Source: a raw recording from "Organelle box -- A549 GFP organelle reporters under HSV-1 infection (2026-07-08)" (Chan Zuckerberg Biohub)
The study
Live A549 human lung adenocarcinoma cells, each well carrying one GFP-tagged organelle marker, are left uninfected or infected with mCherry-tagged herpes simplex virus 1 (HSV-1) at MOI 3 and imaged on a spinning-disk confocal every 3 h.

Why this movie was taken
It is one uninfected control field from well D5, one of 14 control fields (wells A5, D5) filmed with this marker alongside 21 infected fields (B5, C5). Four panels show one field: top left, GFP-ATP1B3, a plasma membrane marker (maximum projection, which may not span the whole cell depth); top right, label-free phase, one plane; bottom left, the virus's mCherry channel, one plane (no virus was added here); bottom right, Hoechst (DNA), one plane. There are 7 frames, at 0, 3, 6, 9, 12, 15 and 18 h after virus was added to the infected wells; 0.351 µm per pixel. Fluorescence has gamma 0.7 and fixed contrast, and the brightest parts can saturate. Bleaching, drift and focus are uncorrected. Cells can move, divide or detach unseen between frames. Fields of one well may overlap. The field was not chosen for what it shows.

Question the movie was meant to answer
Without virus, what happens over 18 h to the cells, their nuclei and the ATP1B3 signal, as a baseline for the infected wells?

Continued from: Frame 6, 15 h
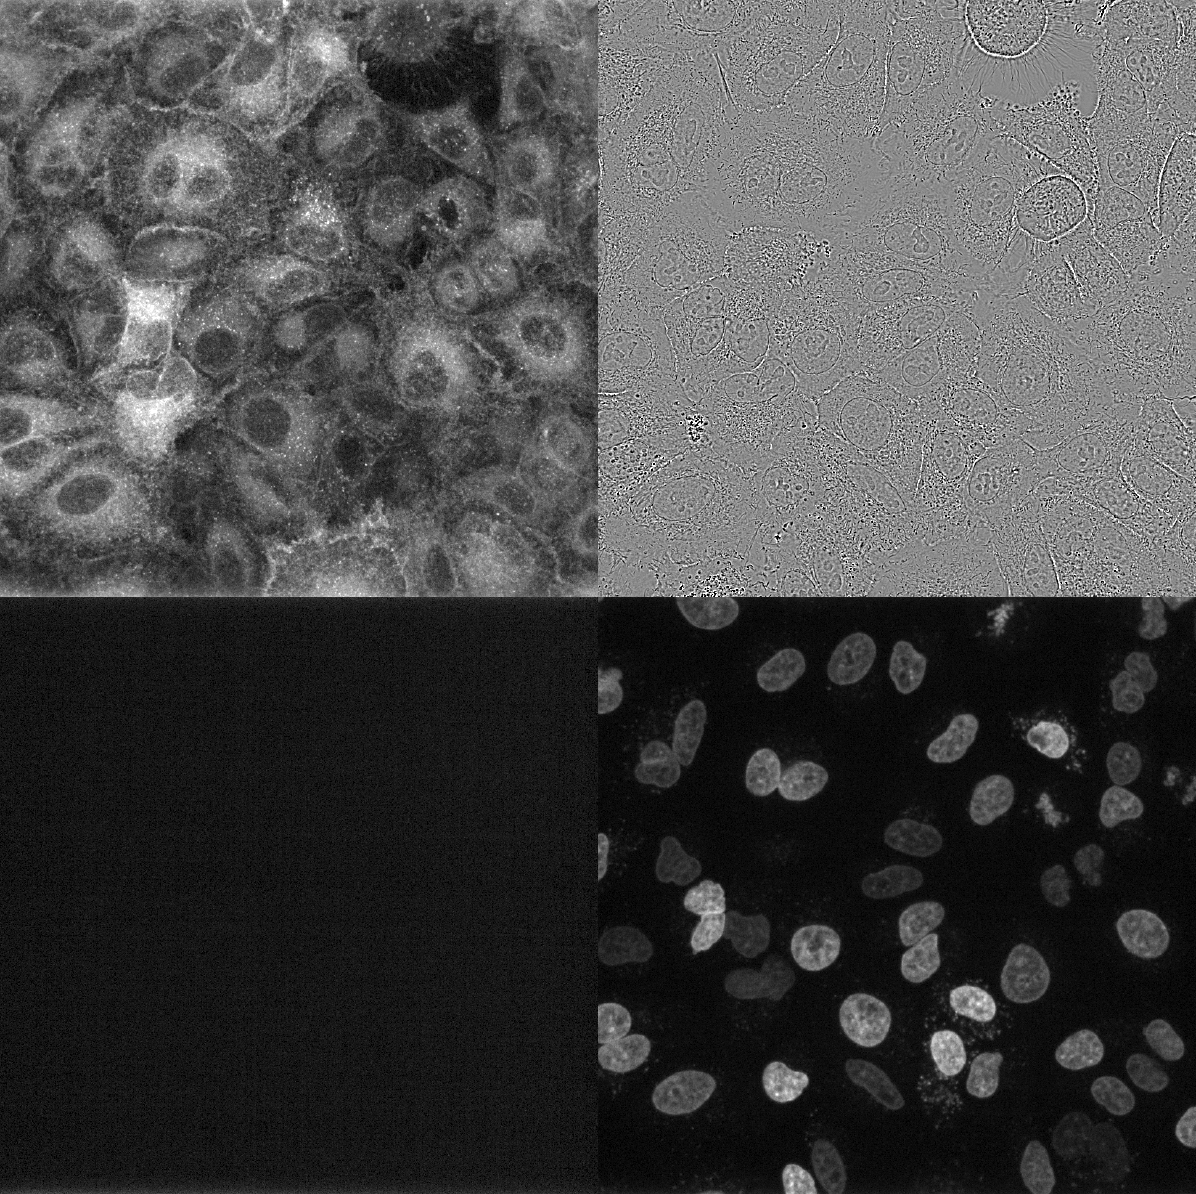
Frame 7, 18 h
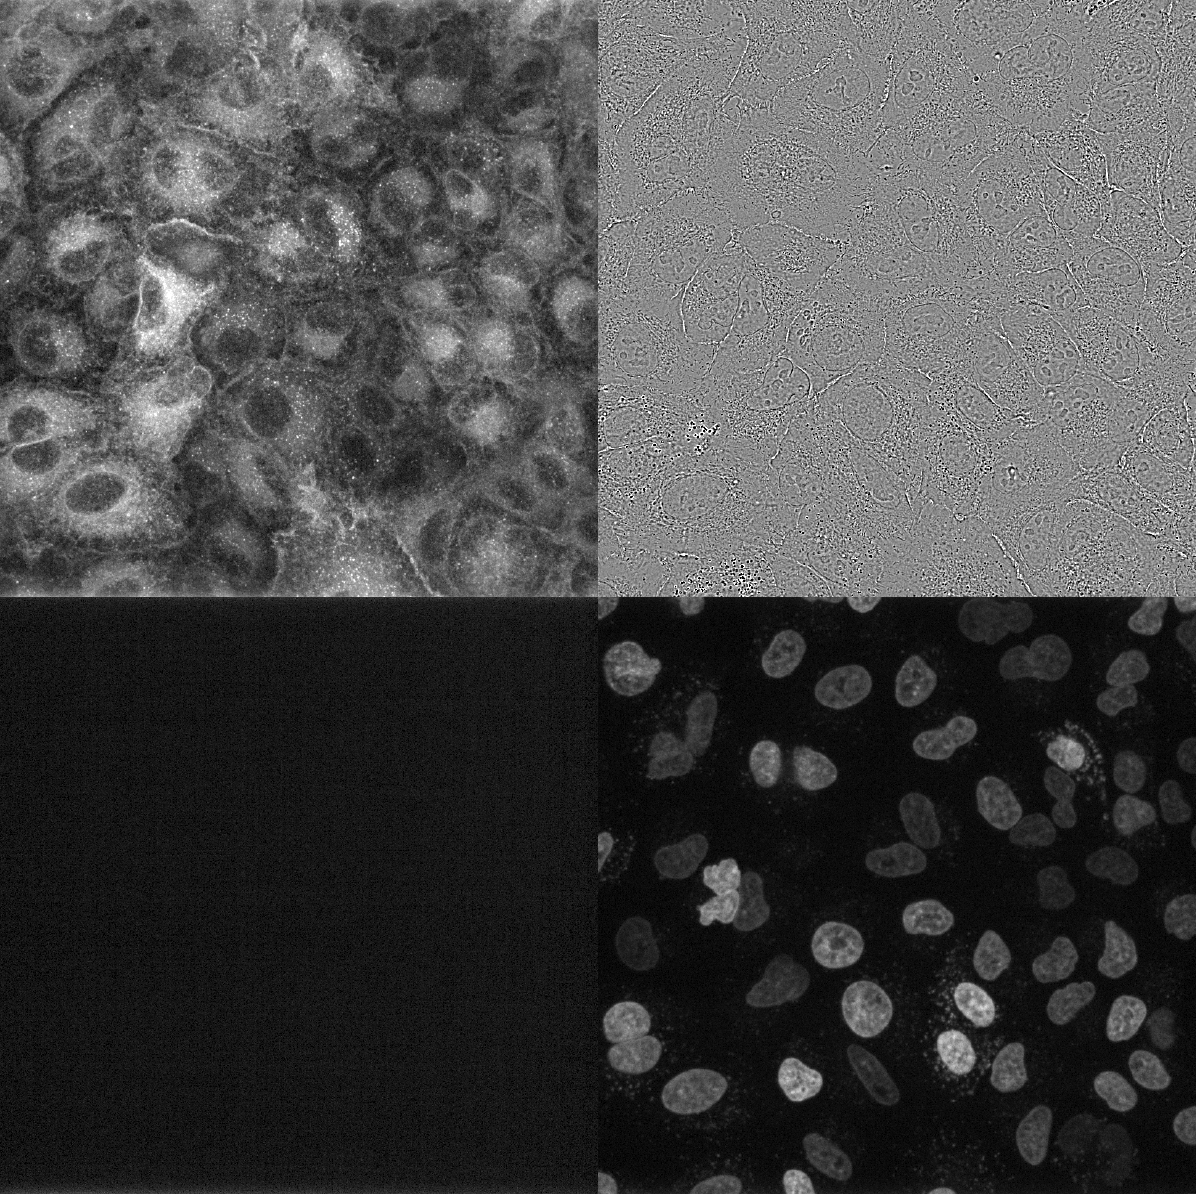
The uninfected layer has closed over almost completely, and no rounded mitotic cell is in view; one such frame shows that the latest divisions are complete, not that proliferation has stopped. The sphere at the top is replaced by flat cells with two dim, lobed nuclei, probably daughters, that fill its gap. The condensed chromosomes right of centre and the two clumps at the right edge have also given way to small interphase nuclei. Two large nuclei at lower right are replaced by about four smaller ones, most simply two whole divisions between frames; these cells are now smaller and more crowded, several with compact juxtanuclear ATP1B3. One large, coarsely textured nucleus at the left edge, still rimmed by ATP1B3, could be preparing to divide.

The former bridge-linked nuclei have moved apart, but ATP1B3 fills the space between them without a visible border, probably a shared secretory-endosomal centre, so the cell still appears binucleate. Other nuclei remain folded or pinched. Cytoplasmic Hoechst puncta, confined mainly to two cells at 0 h, now lie around many nuclei, dim as well as bright, so the dye is probably collecting in an organelle such as the lysosome as imaging goes on.

With mCherry empty, the baseline is proliferation and gap closure, with unequal ATP1B3, irregular nuclei and no clear death.

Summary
These uninfected A549 cells used migration, spreading and division to turn an open layer into a nearly closed sheet. From other work, ATP1B3 helps the Na,K-ATPase reach the surface to sustain ion gradients (PMC8192048). Here it marked contacts, free edges and filopodia, plus a perinuclear haze and puncta.

At 0 h about a quarter of the field was bare. A division had already occurred at the lower right edge by 3 h, and at 6 h three cells were in mitosis; nuclear pairs replaced these by 9 h, when about 4% was bare. Further cells rounded at 12 and 15 h, reopening space locally, and flat interphase cells then took their place. At 18 h no large gap or rounded mitotic cell remained, although one frame without mitosis cannot show arrest. Nuclei rose from about 40 to about 65, probably mostly by division, although cells also entered and left the field. A blebbed cell with compact DNA at 0–6 h flattened by 9 h and had spread by 12 h, so it was not dying.

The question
Partly. For cells and nuclei the baseline is clear: gap closure (26% bare at 0 h, under 1% at 18 h), repeated mitosis (from 3 to 15 h), smaller and more crowded cells at 18 h, and no clear death. Two other control fields, one from this well and one from A5, also close their gaps (about 45% to 3% and 39% to 11%). Lobed, paired and folded nuclei are present from 0 h, so irregular shape alone would not indicate infection; neither would rounding, blebbing or condensed DNA. The mCherry channel stays empty throughout.

For ATP1B3, contact, perinuclear and punctate signal persist, and free edges disappear as gaps close. Mean signal over the cell-covered area falls by about a fifth to a quarter by 9–12 h and then levels off. Juxtanuclear patches are already present at 0 h and are not measurably more contrasted across the field at 18 h; bright puncta decline to 12 h and only partly recover. Crowding, limited projection depth, focus and bleaching prevent a claim about total or surface protein. This is one control field of 14, without infected comparison here.

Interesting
1. A chromatin bridge may have produced a binucleate cell. A Hoechst thread joined two nuclei at 3–9 h, crossing an ATP1B3 border at 6 h; they shared one ATP1B3 outline at 12–15 h and a bright area between them at 18 h. Furrow regression, a known outcome of unresolved bridges (PMC8699595), is likely, but a hidden border is possible. Test with minute-scale imaging of a membrane marker and tagged histone.

2. Cytoplasmic Hoechst puncta spread with time. Two bright-nucleus neighbours show them from 0 to 18 h and apparently never divide, but by 18 h many cells carry them, dim nuclei included, and their number rises several-fold while nuclear stain dims. Two other control fields do the same. Dye collecting in lysosomes is likely; weak dye efflux, damage or mycoplasma are not excluded. Puncta alone would not indicate infection. Test with LysoTracker, efflux inhibitors, mycoplasma PCR and unstained controls.

3. ATP1B3 dims early without virus, by about the same fraction in two other control fields. This could mean bleaching, thinner spread cells or lower expression. The decline is fairly sure, the cause is not, and infected wells must be read against it. Test with wells imaged only at the end, full z-stacks and surface biotinylation.

